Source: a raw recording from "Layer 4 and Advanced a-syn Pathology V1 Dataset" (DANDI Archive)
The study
Alpha-synuclein preformed fibrils, which seed Lewy-like aggregates, were injected into mouse primary visual cortex (V1), and neuronal calcium was imaged there in vivo months later. The file does not say whether this mouse got fibrils or was a control.

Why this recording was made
It is one of many runs collected to follow layer 4 activity 3-6 months after injection; this is a spontaneous activity run at 3 months in live Scnn1a-Cre:GCaMP8s mouse 1158. Two-photon imaging of one plane shows GCaMP8s, targeted mainly to layer 4 excitatory neurons; it brightens when they fire and does not label aggregates. Left: fluorescence, fixed contrast. Right: same field, dF/F above each pixel's 30th percentile in this clip, 0% (black) to +119% (white); fine speckle is noise, embossed edges are tissue motion. Raw rate 10 Hz; 4 raw frames averaged per movie frame (0.4 s), so faster events are blurred. The clip is 0-59.6 s, 150 frames, an excerpt (raw frames 2172-2771 of 3000). Frames were rigidly aligned and smoothed; bleaching is uncorrected. Spatial scale not recorded; the view may be rotated or mirrored. Not chosen for its content, so it may be uneventful.

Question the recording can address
Which cells change in brightness without a stated visual stimulus, when, and how are these changes distributed in space and time?

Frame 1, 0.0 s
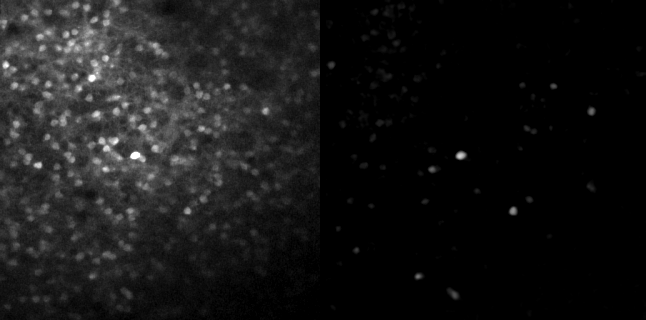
The cells in view are mainly excitatory neurons of layer 4 in mouse V1, the layer that receives strong visual input from the thalamus and passes it on within the cortex. From other work, these neurons also excite one another and are restrained by local inhibitory cells, which are not targeted here, so they can fire without a stated stimulus. Spikes open voltage-gated calcium channels, and GCaMP8s in the soma binds the incoming calcium and brightens, then dims as calcium is cleared. The run asks which cells do this spontaneously, and whether singly or together. Seeded alpha-synuclein could disturb that balance, but aggregates are unlabelled and this mouse's treatment is not given.

At the start the population is sparsely active. Scores of somata are visible against hazy, probably neuropil and out-of-focus, fluorescence, yet only a handful stand well above their own baseline. One soma is strongest, and the other clearly elevated cells are scattered rather than clustered. Many cells with bright resting fluorescence show almost no dF/F, so their brightness probably reflects indicator level or focus more than current firing. Fainter elevation in many somata of the densely labelled region could be weak shared activity, though unbleached early signal could contribute. One frame cannot show whether the active cells are rising or decaying.

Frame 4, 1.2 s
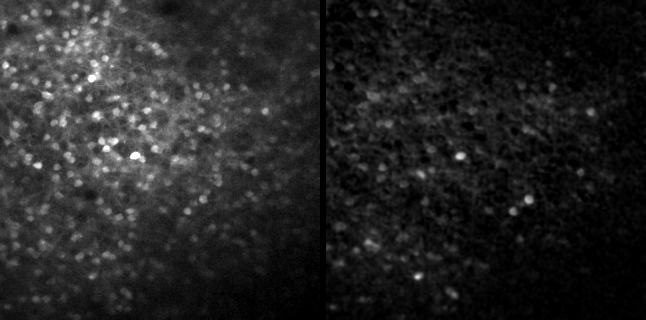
The layer 4 network shifts from scattered firing to a broad, shared rise in activity. Until 0.8 s most of the strongest cells at the start, including the brightest soma, were dimming, as expected when calcium is cleared after earlier spikes. A few cells were already climbing on their own, notably one beside a fading neighbour, so adjacent neurons were not locked together.

By 1.2 s, within one 0.4 s frame, fluorescence rises by about 20% in both densely and sparsely labelled tissue, and by less in the barely labelled corner, while several somata brighten further and the brightest recovers. The haze is probably calcium in many fine dendrites and axons of labelled cells, driven by a common input or by recurrent excitation. Dark gaps are probably unlabelled or quiet somata and vessels. The haze is weaker than the best somata, so many cells may add only a few spikes. A small focus shift could contribute, but the uneven brightening of somata argues against it being the whole cause.

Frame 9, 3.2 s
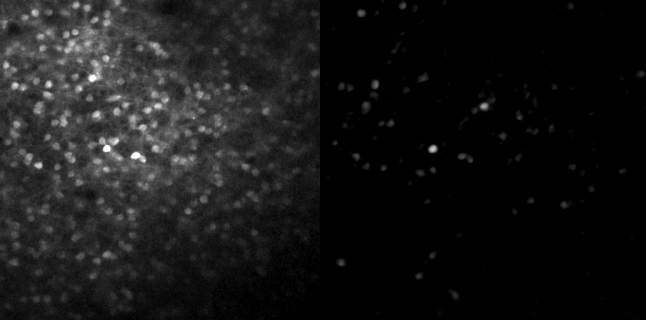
The layer 4 network finishes its shared activation and returns to sparse firing, with different cells now leading. The neuropil signal peaks near 1.6 s, fades first in the sparsely labelled tissue, lingers where labelling is dense until 2.4 s, then collapses by 3.2 s to about 10% below baseline. Common drive has probably ended, and thin processes, with their high surface-to-volume ratio, clear calcium quickly. Even barely labelled tissue drops, so a field-wide intensity or focus change may exaggerate the final fall; but in layer 2/3 of mouse V1 real neuropil fluctuations are themselves coherent over at least 200 micrometres (PMC5519560), so the breadth alone does not prove an artefact.

Individual somata keep their own timing. The earlier brightest cell dims by 2.0 s while a nearby neuron climbs from 1.6 s, stays strongest through 2.8 s, and begins to decay at 3.2 s, probably after a burst of several spikes. Late in the event, another neuron lights up at 2.8 s with short radiating processes, probably proximal dendrites filled with spike-evoked calcium; these fade by 3.2 s while its soma stays elevated. So the shared rise did not recruit all cells equally or simultaneously.

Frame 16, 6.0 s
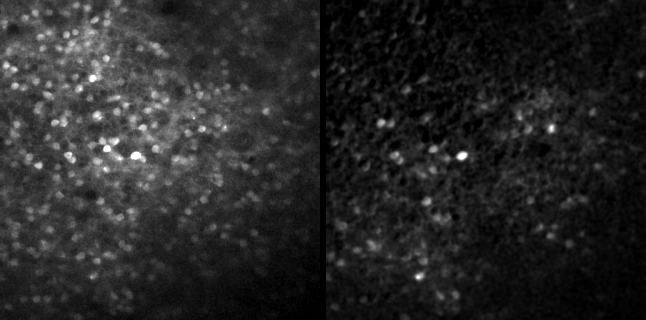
The layer 4 network passes through a quiet interval and then re-enters shared activity led again by the soma that was strongest at the start, now joined by new cells. Through 4.0 s the neuropil stays dark and the previous leader fades as calcium is cleared, yet one neuron brightens modestly on its own, so the lull is not complete silence.

From 4.4 to 4.8 s patchy neuropil signal returns. The returning soma, a close neighbour of the last leader, climbs steeply to near-maximal dF/F by 5.2 s and holds it to 6.0 s, probably through continued firing. Another distant soma rises in parallel beside a persistent local patch of neuropil, suggesting uneven input. Recruitment is staggered: more somata, including an adjacent pair, come up between 5.6 and 6.0 s as the haze spreads.

Tissue shift from about 4.8 s, with embossed cell edges strongest at 6.0 s in the densest labelling, makes weak signals there unreliable. The mouse may have moved, and movement or arousal can raise V1 activity, but neither was measured here.

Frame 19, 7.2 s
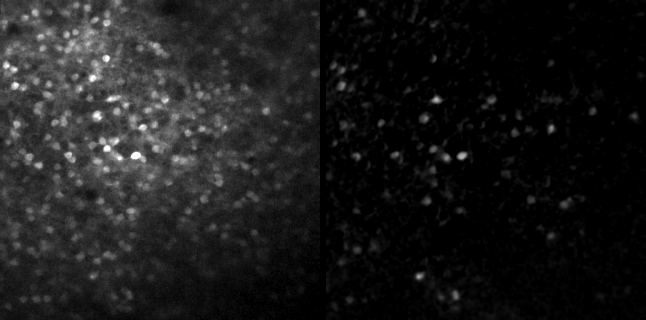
The layer 4 network ends its second shared activation much as it ended the first: common activity fades while a staggered set of neurons stays elevated. The neuropil signal is still widespread at 6.4 s, weakens at 6.8 s and almost vanishes by 7.2 s, including the local patch beside the distant active soma. The collapse again reaches barely labelled tissue, so a focus or intensity change probably steepens it.

The leader stays near maximal through 6.8 s and dims only at 7.2 s, suggesting that sustained firing is giving way to calcium clearance. The soma just beside it climbs from 6.0 to 6.8 s, while the adjacent pair that came up earlier fades. Another neuron appears at 6.8 s and brightens by 7.2 s as the haze disappears, so some cells probably fire after the common drive has waned. Embossing eases in the densest labelling, so some somata emerging there may be unmasked by tissue returning to position rather than newly active.

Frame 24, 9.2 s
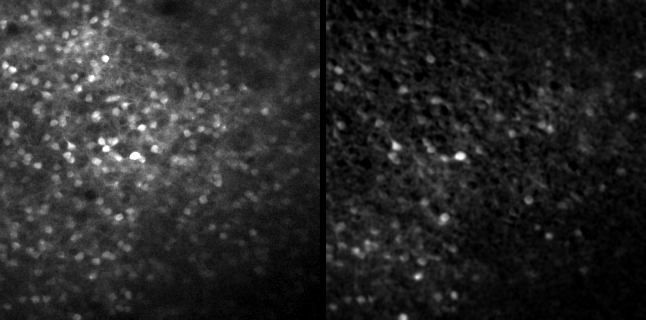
The layer 4 network falls briefly quiet, then enters a third shared activation that recruits cells in a staggered order. At 7.6 s only already active somata remain elevated, and most are fading as calcium is cleared. Neuropil signal returns at 8.0 s. Within that same frame, a neuron with a tapering outline brightens beside a modestly active neighbour, and it stays elevated through 9.2 s. The taper is probably the base of a dendrite filled with spike-evoked calcium.

The brightest soma dims until 8.0 s, then climbs to near maximum by 9.2 s, so it probably resumes firing rather than simply decaying. Another neuron emerges at 8.4 s and keeps brightening, while neuropil and small somata in the more sparsely labelled tissue below it join by 8.8 to 9.2 s. This later local recruitment suggests that excitation reaches subregions unevenly. Embossing in the densest labelling at 9.2 s signals renewed tissue motion, making weak changes there unreliable.

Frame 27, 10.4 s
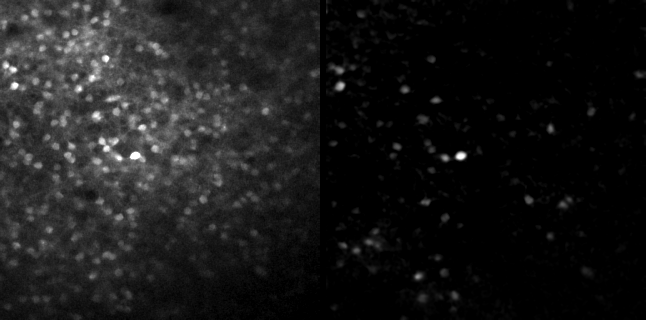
The layer 4 network ends its third shared activation, leaving a scattered set of neurons elevated. Neuropil signal weakens unevenly but remains at 10.0 s, after the embossing has eased, so tissue motion does not explain all of it. It then nearly disappears within one frame at 10.4 s, again even in barely labelled tissue, so a focus or intensity change probably adds to falling calcium.

The leading neuron reaches the display maximum by 9.6 s and stays there, probably through repeated spikes. Its close neighbour brightens sharply at 9.6 s, then dims, so it probably fired a shorter burst. The tapered neuron and the one recruited at 8.4 s are already fading by 9.6 s, while a soma at the edge of the dense labelling keeps brightening to 10.4 s.

The three shared activations began about 3 to 4 s apart, hinting at slowly fluctuating drive, but three cycles cannot establish a rhythm or exclude recurring focus changes.

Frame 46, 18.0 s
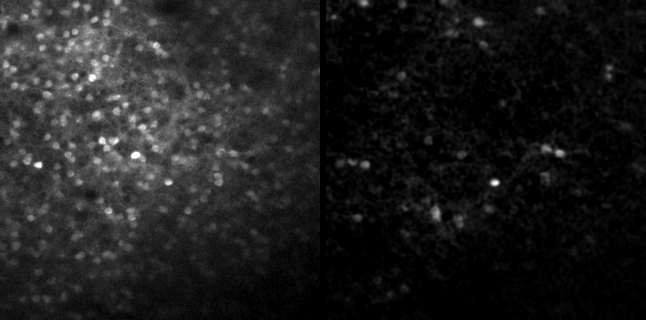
The layer 4 network passes through a fourth shared activation, falls almost silent, then restarts weakly with different leaders. Neuropil signal is widespread at 11.6 to 12.0 s, with many small somata joining in the sparsely labelled tissue, but has largely gone by 12.8 s, when embossing reveals tissue motion. The contrast of resting somata against their surroundings then dips by about 15% at 13.2 s and recovers by 14.0 s, so a brief focus change probably deepens this lull.

Five neurons outlast it. The long-standing leader stays near maximal through 14.4 s, probably through continued spiking. A neuron below it, already climbing at 11.6 s, a distant soma newly bright at 12.8 s and two neighbours at the margin of the view also persist. By 15.6 s the leader has dimmed, the neuron below it has vanished, and the distant soma is fading.

At 16.0 s haze flares for one frame in the dense labelling alone and is gone by 16.4 s. At 16.8 s a small group of somata with patchy neuropil lights up, suggesting local excitation. By 18.0 s it is stronger, an isolated neuron is brightest, and an adjacent pair is active, one with a thin process that is probably a calcium-filled dendrite.

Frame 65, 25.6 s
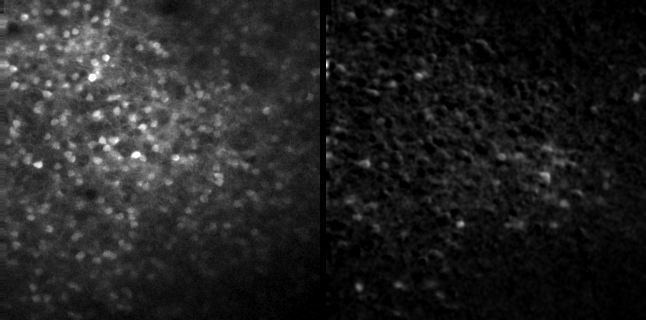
The layer 4 network cycles twice more between quiet and activity, ending in a fifth strong shared activation led by new cells. By 19.2 s the restart has collapsed; its brightest neuron is dimming as calcium clears and is barely visible by 20.4 s. An adjacent pair below it then rises together to 21.6 s, probably from shared input or coupling, and is gone by 23.2 s. At 19.2 and 23.2 s fluorescence lies 11 to 14% below baseline even in barely labelled tissue, so a field-wide intensity or focus change may exaggerate these silences.

By 24.4 s neuropil signal spreads widely, strongest around a soma with radiating processes, probably calcium-filled dendrites, and a bright neighbour. Several brightly labelled somata remain dark holes in this haze, so activity in surrounding processes need not mean those cells fire strongly. By 25.6 s that focus fades and the strongest patch lies at the opposite edge of the dense labelling, while two somata in the sparse tissue persist. Heavy embossing makes other changes unreliable. The uneven spacing of activations weakens the idea of a regular rhythm.

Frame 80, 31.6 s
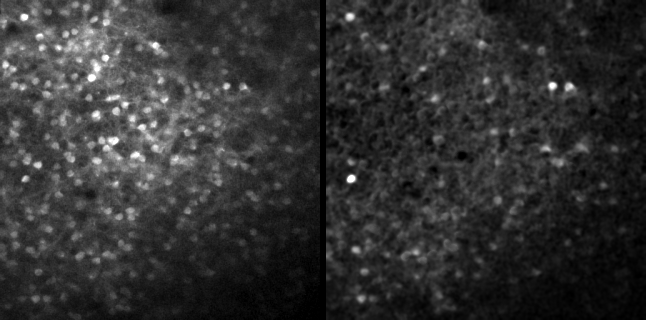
The layer 4 network carries its fifth shared activation through a second peak, goes nearly quiet, then enters a sixth led by other cells. Neuropil signal is highest at 26.4 s, as the sparse tissue joins, with one soma and a close pair in the strongest patch standing out. It drops by 26.8 s, but haze returns in the dense labelling at 27.6 to 28.0 s while the sparse tissue stays near baseline. Embossing and lower somatic contrast make that return unreliable, yet one neuron there jumps to near the display maximum at 28.0 s and stays elevated, so it probably bursts. The haze is gone by 28.8 s, whereas the pair dims gradually through 30.4 s, probably because larger somata clear calcium more slowly.

Weak neuropil signal returns at 30.4 s and is widespread by 31.2 to 31.6 s. Two neighbouring neurons, barely detectable at 30.4 s, are now near the display maximum, probably bursting on shared input or mutual excitation. A distant soma also jumps, so both quiet and already active cells are recruited. With little embossing now, lateral motion cannot explain these rises, though focus or intensity could still contribute. The largest dark soma in the haze still brightens by about 30% between 30.4 and 31.6 s, so a dark soma may merely be below its own baseline.

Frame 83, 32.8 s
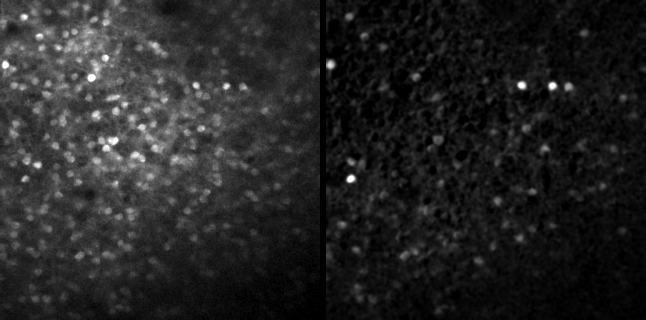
The layer 4 network lets its sixth shared activation subside, but one more neuron fires strongly before the common drive wanes. This cell, next to the two active neighbours and undetectable at 31.6 s, reaches the display maximum by 32.0 s and stays there, probably through a burst and continued spiking. The three may share an input or excite one another, but their timing differs: the middle one stays near maximal while the outer member of the original pair dims by 32.8 s. The distant soma also remains near maximum, and a neuron at the margin of the view climbs from 32.0 s.

Neuropil signal is still widespread at 32.0 s, weakens by 32.4 s and by 32.8 s has lost more than half its height, while many weakly active somata dim. It still lies about 10% above baseline, so shared drive has probably weakened without ending. One brightly labelled soma, the leader of earlier activations, looks like a dark hole throughout. It is still among the brightest resting cells and dims along with the haze, so it is below its own high baseline rather than demonstrably silent.

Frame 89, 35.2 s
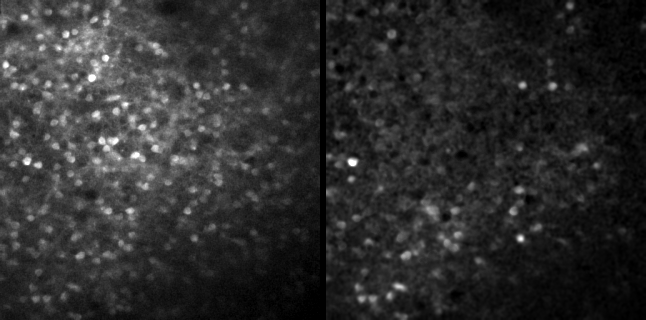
The layer 4 network moves from the sixth activation into a seventh that begins locally, in the sparsely labelled tissue, and then spreads. The trio winds down out of step: the outer cell fades first, then the middle one, while the late joiner stays near maximum through 34.4 s before calcium clearance dominates. The distant soma dims steadily from 33.2 s as its close neighbour climbs from faint to the display maximum by 35.2 s. That exchange shows separate spiking in adjacent cells, though it does not show that one drives the other.

By 33.6 s an isolated soma brightens in the sparse tissue; it peaks near 34.0 s, then decays. A radiating patch strengthens by 34.0 s around a soma, probably its calcium-filled dendrites plus nearby neuropil, while an adjacent soma stays dark. More small somata join nearby, and sparse-tissue neuropil reaches about 30% above baseline, as high there as in the sixth activation. Haze in the dense labelling grows more slowly, to about 18% by 35.2 s. With little embossing now, this uneven spread suggests local excitation before wider recruitment, though the haze flickers between frames and focus could contribute.

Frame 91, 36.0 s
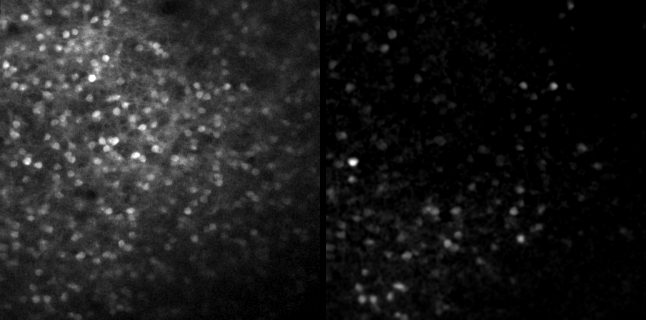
The layer 4 network lets its seventh activation lapse, and activity contracts to individual somata and the sparsely labelled tissue where it was strongest. Neuropil signal in the dense labelling thins at 35.6 s and is back at baseline by 36.0 s, but a patchy remnant about 8% above baseline persists around the active cells of the sparse tissue, consistent with a more local drive there. The barely labelled tissue drops in that last step too, yet the contrast of somata against their surroundings barely falls, so a focus or intensity change can probably explain only part of the drop.

The radiating patch shrinks toward the somata at its centre as its surrounding haze fades, as expected if thin processes clear calcium before cell bodies; the adjacent soma stays dark. The neuron that took over from the distant soma holds the display maximum, probably through continued spiking, while the late joiner of the trio keeps fading. A small cluster of somata far into the sparse tissue dims only modestly, so these cells had probably fired recently or are still firing weakly.

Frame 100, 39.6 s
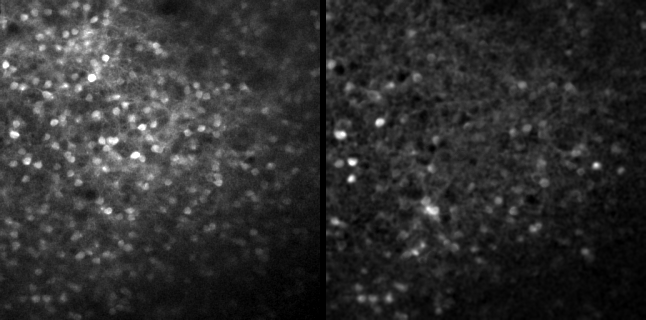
The layer 4 network falls almost silent, then rebuilds over about 2 s into an eighth shared activation with both new and returning leaders. At 36.8 s only a few somata stay elevated and fluorescence lies about 10% below baseline even in barely labelled tissue, so a focus or intensity change may deepen the lull. Faint activity returns first in the sparse tissue at 37.2 s. Two neurons, weak at 37.6 s, are strong by 38.4 s and brighter still at 39.6 s, probably firing repeatedly.

Neuropil signal spreads by 38.4 s, but embossing makes weak changes unreliable until it eases at 39.6 s, when the haze is stronger. The old leader dims, then rebounds in that last step together with its close neighbour, so cells that earlier took turns can also be co-active. The radiating patch in the sparse tissue rebuilds around its bright soma, probably through renewed dendritic and local excitation. Another soma in the sparse tissue peaks near 38.4 s and fades, while a separate one near the thinly labelled margin jumps at 39.6 s, so recruitment is again staggered.

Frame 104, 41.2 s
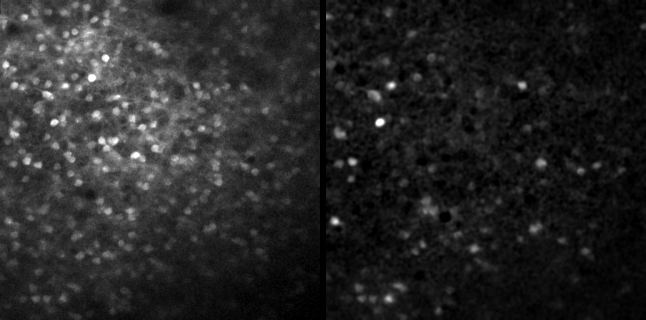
The layer 4 network takes its eighth shared activation to a peak and then lets it fade only about halfway, while late-recruited neurons stay active. Neuropil signal is strongest near 40.0 s, over 20% above baseline, then declines stepwise but is still 11 to 16% above baseline at 41.2 s. This gradual, incomplete fall fits waning drive and calcium clearance better than a single abrupt focus change, and suggests that some shared drive continues.

At the peak, a neuron in the dense labelling and another far across the field, the late joiner of the earlier trio, jump together, stay bright through 40.4 s, then begin to dim. Their similar timing suggests a common input, although frame averaging hides their order. A second tapered neuron, distinct from that of the third activation, also rises and peaks near 40.4 s, its probable dendritic base visible. A neighbour holds the display maximum, probably by continued spiking.

The earlier adjacent pair dims out of step, its lower cell first, and the radiating patch contracts. Another distant soma instead brightens as the haze recedes, so individual cells again outlast the peak of common drive.

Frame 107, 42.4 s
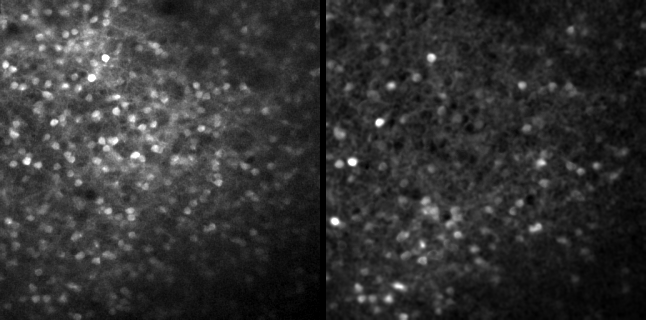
The layer 4 network barely rests before a ninth shared activation begins, this time with strong recruitment in the sparsely labelled tissue. Neuropil signal never returns to baseline: still about 12% above it at 41.6 s in the dense labelling, it reaches about 22% there and 36% in the sparse tissue by 42.4 s. The barely labelled corner brightens less, so the rise is uneven; a uniform intensity change cannot explain all of it, though it could contribute. About 70 somata now exceed 40% dF/F, the broadest recruitment so far.

Recruitment begins with individual cells. One neuron in the dense labelling, modest at 41.2 s, is near the display maximum by 42.0 s, and another there joins in that step, probably through bursts of spikes. Two neurons already at or near maximum stay bright across the gap, probably through continued spiking, while the tapered neuron fades as calcium is cleared.

In the sparse tissue, the radiating patch strengthens and several surrounding somata climb progressively, including cells on the far side of its dark neighbour. This clustering fits shared local input or recurrent excitation, although slight tissue shift makes the edges around that dark soma unreliable.

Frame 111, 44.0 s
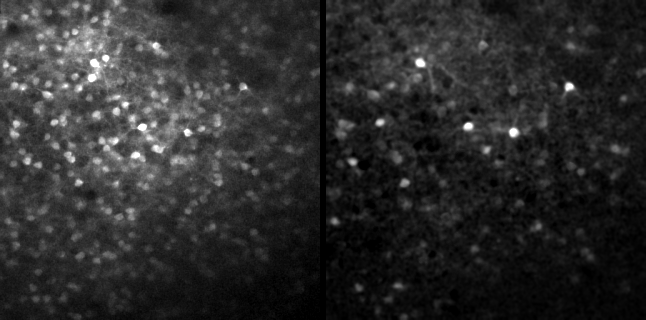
The layer 4 network shifts its ninth shared activation from the sparse tissue into the dense labelling, where new leaders fire in sequence. The sparse-tissue cluster weakens after 42.8 s, its neuropil falling from about 33% to 11% above baseline by 44.0 s, and several older leaders dim as calcium clears. Neuropil in the dense labelling stays near 20%, so a uniform intensity drop cannot explain this, though uneven focus change might contribute.

One neuron in the dense labelling emerges at 42.8 s and stays near maximal from 43.2 s, probably through sustained spiking. A close neighbour peaks at 43.6 s and fades, while another nearby soma emerges then and reaches maximum at 44.0 s. Local neuropil brightens around them, fitting shared input or recurrent excitation, without showing who drives whom.

Two distant neurons also reach maximum at 44.0 s. One, weak a frame earlier, shows two thin processes, probably dendrites filled with spike-evoked calcium, while a fading neighbour confirms separate timing.

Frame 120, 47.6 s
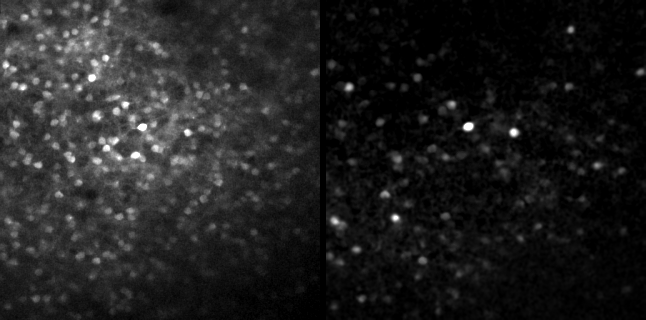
The layer 4 network passes through a tenth, brief shared activation and subsides to a low level, with several neurons outlasting it. Neuropil signal thins by 44.8 s, jumps across much of the field at 45.2 s, dips at 45.6 s, rises again more weakly at 46.0 s, then falls to about 5% above baseline by 47.6 s, more in the sparse tissue. Two somata in the sparse tissue and another at the edge of the dense labelling become strong with the haze, fitting a common input, and remain elevated at 47.6 s. A distant soma peaks slightly later, at 45.6 to 46.8 s.

The neuron with two processes loses them by 44.8 s while its soma fades over about 2 s, again consistent with faster clearance in thin dendrites. One of the two persistent leaders in the dense labelling dims until 45.6 s, then rebrightens with the second rise at 46.0 s and is at maximum from 46.4 s onward, so a fresh burst probably began under renewed shared drive and firing continued as that drive waned. The other stays bright throughout, probably through continued spiking.

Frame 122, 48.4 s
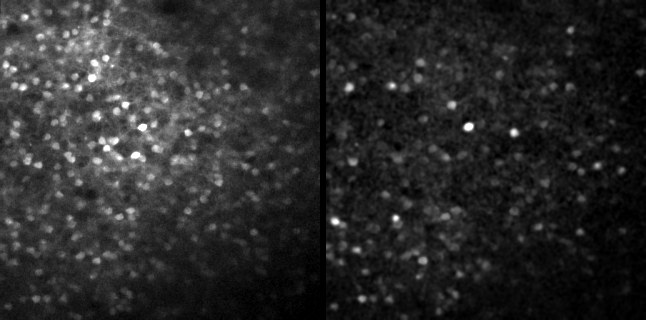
The layer 4 network enters an eleventh shared activation, with individual cells moving before the haze. At 48.0 s a few somata in the dense labelling brighten slightly while the surrounding neuropil hardly changes; one of them already dims by 48.4 s. Neuropil signal then spreads within one frame to about 15% above baseline, close to the peak of the first activation, and many small somata in the sparse tissue become visible. The barely labelled tissue lifts slightly too, so an intensity or focus change may account for part of this rise.

Selective changes are better evidence of firing. One soma in the dense labelling, weak until 48.0 s, brightens sharply at 48.4 s while its immediate neighbour changes little, probably reflecting a short burst. Of the two persistent leaders, one holds the display maximum, probably through continued spiking, while the other dims slightly, as do several other previously active cells, so calcium clearance continues in some neurons as others are recruited.

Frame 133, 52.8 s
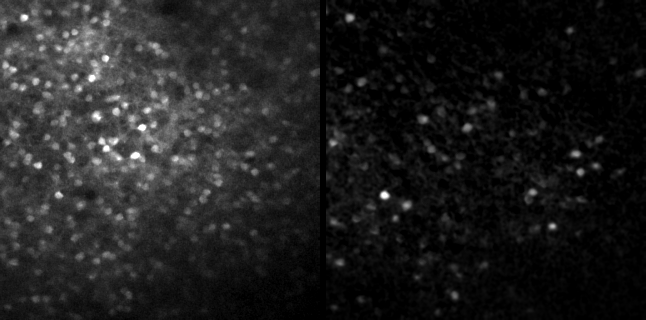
The layer 4 network takes its eleventh shared activation to a field-wide peak at 48.8 s, about 22% above baseline, then contracts it into the dense labelling and winds down while a few cells fire late. At 49.2 s the sparse-tissue neuropil drops sharply while a local patch in the dense labelling strengthens around a few somata. This opposite change argues against a uniform intensity shift, though tissue motion streaks the haze. The neuropil fades over the next 2 s, probably as shared drive wanes.

The two long-lasting leaders now run down, one to a dF/F of about a third by 52.0 s, the other more slowly, still near 60% at 52.8 s; their decline over seconds fits reduced firing with calcium clearance rather than an abrupt stop. A neuron in the dense labelling rises instead, peaking near 51.6 s, and a distant adjacent pair is strongest near 52.0 s.

As the neuropil weakens to about 5% above baseline, one soma at the lower margin of the dense labelling brightens at 52.0 s and is at maximum by 52.4 s, with a weaker neighbour. It probably bursts without strong population-wide drive; embossing makes fainter changes unreliable.

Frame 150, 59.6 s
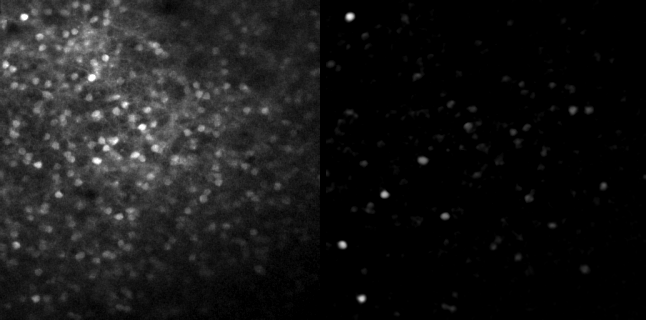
The layer 4 network passes through a twelfth shared activation, a weaker echo, and then near silence with a few scattered neurons still elevated. Neuropil signal is widespread at 54.0 s and lasts to 54.8 s in the dense labelling, where embossing makes weak changes unreliable. It falls to baseline by 55.6 s, returns weakly from 56.0 s, strongest in the sparse tissue at 56.8 s, and is gone by 57.6 s. At 59.6 s the field lies about 6% below baseline even in barely labelled tissue, so focus or intensity may contribute.

Leadership keeps turning over. One neuron in the dense labelling is at maximum at 54.0 s and fades after 55.2 s; its close neighbour appears near 57 s, peaks near 58.4 s, then dims, so the two probably burst separately. A tapered patch beside another soma outlasts that cell's peak, so it may include other processes or cells, not just a fast-clearing dendrite.

The soma that burst late in the previous event dims by 54.8 s, returns to maximum by 56.0 s and is still strong at the end, as are two far-apart marginal somata and another that appears by 57.2 s, probably through spiking that persists beyond the common drive. Across this clip, recurring shared activity thus recruits changing subsets, without revealing whether alpha-synuclein pathology shapes them.

